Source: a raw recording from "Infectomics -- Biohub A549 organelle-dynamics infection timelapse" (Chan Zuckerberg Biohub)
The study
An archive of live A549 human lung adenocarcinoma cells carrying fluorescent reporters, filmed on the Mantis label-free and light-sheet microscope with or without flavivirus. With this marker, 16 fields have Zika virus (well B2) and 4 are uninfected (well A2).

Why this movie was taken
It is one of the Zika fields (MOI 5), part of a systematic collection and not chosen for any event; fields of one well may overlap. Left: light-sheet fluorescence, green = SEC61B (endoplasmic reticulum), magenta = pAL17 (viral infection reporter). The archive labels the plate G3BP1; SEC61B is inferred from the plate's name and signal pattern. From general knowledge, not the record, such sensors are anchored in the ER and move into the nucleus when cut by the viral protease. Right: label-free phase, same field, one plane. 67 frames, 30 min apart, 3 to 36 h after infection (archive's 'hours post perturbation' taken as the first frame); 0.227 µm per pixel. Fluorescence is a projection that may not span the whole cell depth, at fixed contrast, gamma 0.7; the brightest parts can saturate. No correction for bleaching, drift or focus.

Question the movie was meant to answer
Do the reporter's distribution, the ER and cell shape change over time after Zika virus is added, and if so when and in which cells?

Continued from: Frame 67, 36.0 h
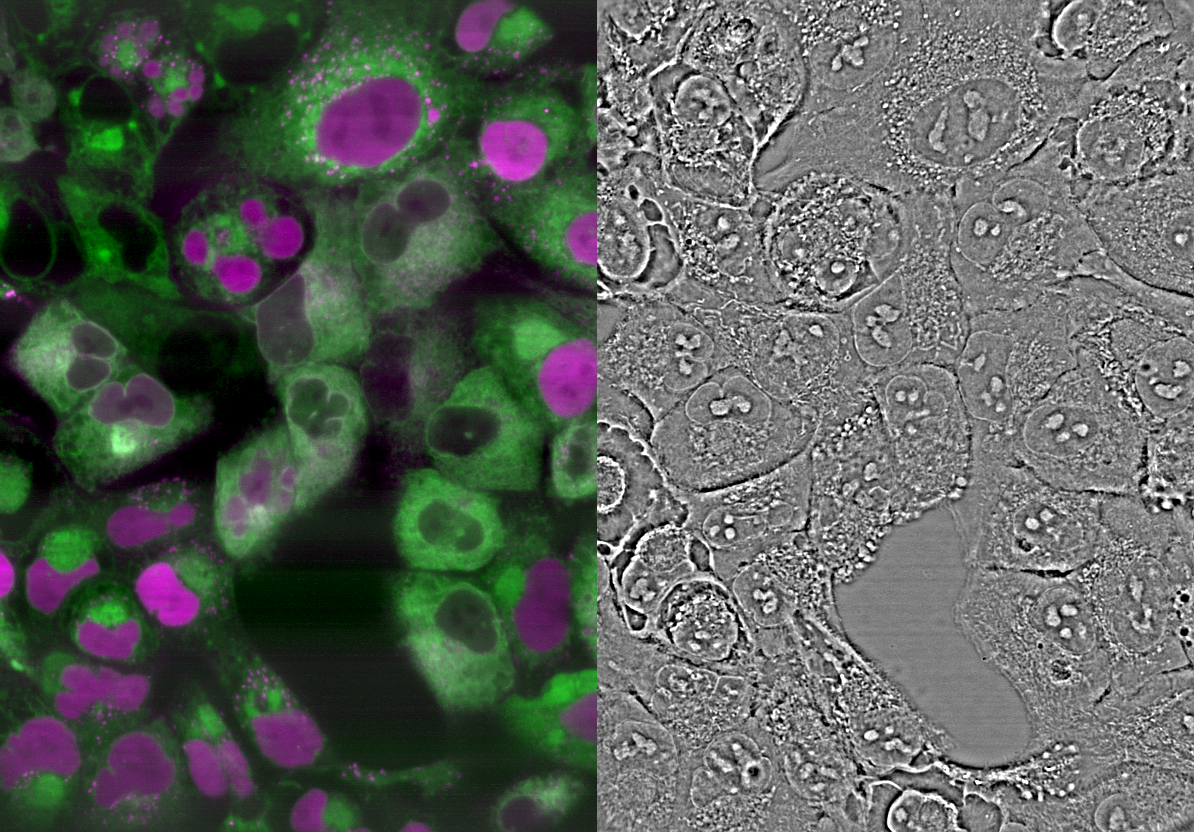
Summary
SEC61B marks the ER, where flaviviruses build their replication sites. pAL17 is presumably held there until viral protease frees it to enter the nucleus. From 3 to about 14 h, mitosis dominated. Cells rounded, lost their nuclear envelopes and rebuilt nuclei inside ER membrane, and soluble reporter re-entering those nuclei mimicked protease activity. Several daughters kept lobed or multiple nuclear compartments.

From 15 to 19 h, SEC61B gathered beside the nucleus in a few upper cells, one of them probably just divided. By 19 h two nondividing nuclei, at the upper right and the gap's left edge, had roughly doubled their pAL17. Between 22 and 26 h many more filled, including a probable fused pair and several lower-left cells; the large upper nucleus refilled later, mostly after 26 h. Two SEC61B-bright cells followed from about 31 and 34 h. Some ER masses dispersed or re-formed. Divisions still occurred near 18 and 25 to 26 h, and one cell that rounded at 31 h had probably divided by 36 h. By then several cells had rounded or wrinkled margins, without proven death.

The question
Largely yes for the reporter and ER, less clearly for shape. The area where pAL17 fills nuclei and exceeds SEC61B grew from about 2.5% of the field at 15 h to 8% at 26 h and 11% from 33 h. A second field of the same Zika well rose similarly, whereas two uninfected fields stayed at or below about 3%. The rise came without mitosis in the best-followed cells, but some neighbours stayed low through 36 h. Compact juxtanuclear ER masses appear from 15 to 19 h and are widespread by 26 h; the uninfected fields show almost none. Early rounding (8.5, 13.0 h) is mitotic; late contraction with nuclei still bounded (36.0 h) suggests damage, though two edge cells rounded late with mitosis-like ER. The controls make infection the likely cause, but they come from one other well, and no independent viral marker confirms which cells are infected. High baselines obscure onset.

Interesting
1. Sister cells disagree. In both SEC61B-bright pairs born at 12 to 12.5 h, only the lower sister shows a late nuclear reporter rise, and in the mid-left one the ER mass forms before the nucleus fills. Unequal inheritance of virus, separate later infection or different antiviral responses could explain this. The discordance is fairly certain, its cause unknown. Lineage tracking with viral RNA FISH and an interferon reporter would test it.

2. Divisions often yield multi-compartment nuclei, and one such sister pair probably fused at about 24 h. Similar nuclei occur in the uninfected field, so a viral cause is unlikely to be needed. The late left-edge mitosis, over four hours against about one for earlier cells, is a better but single candidate for a viral effect. Compare error rates and mitotic durations between wells using H2B and membrane markers.

3. ER masses often lie against flattened or indented nuclei, yet some disperse within hours. Stable masses may be replication sites; in HeLa cells Zika's perinuclear ER clusters grow from about 16 h, independently of microtubules and actin (PMC10754076). Transient ones may be stress or shape responses. I am moderately confident of two behaviours. Test with dsRNA and NS3 staining, correlative electron microscopy, ER-stress reporters and, for the transient masses, microtubule inhibition.

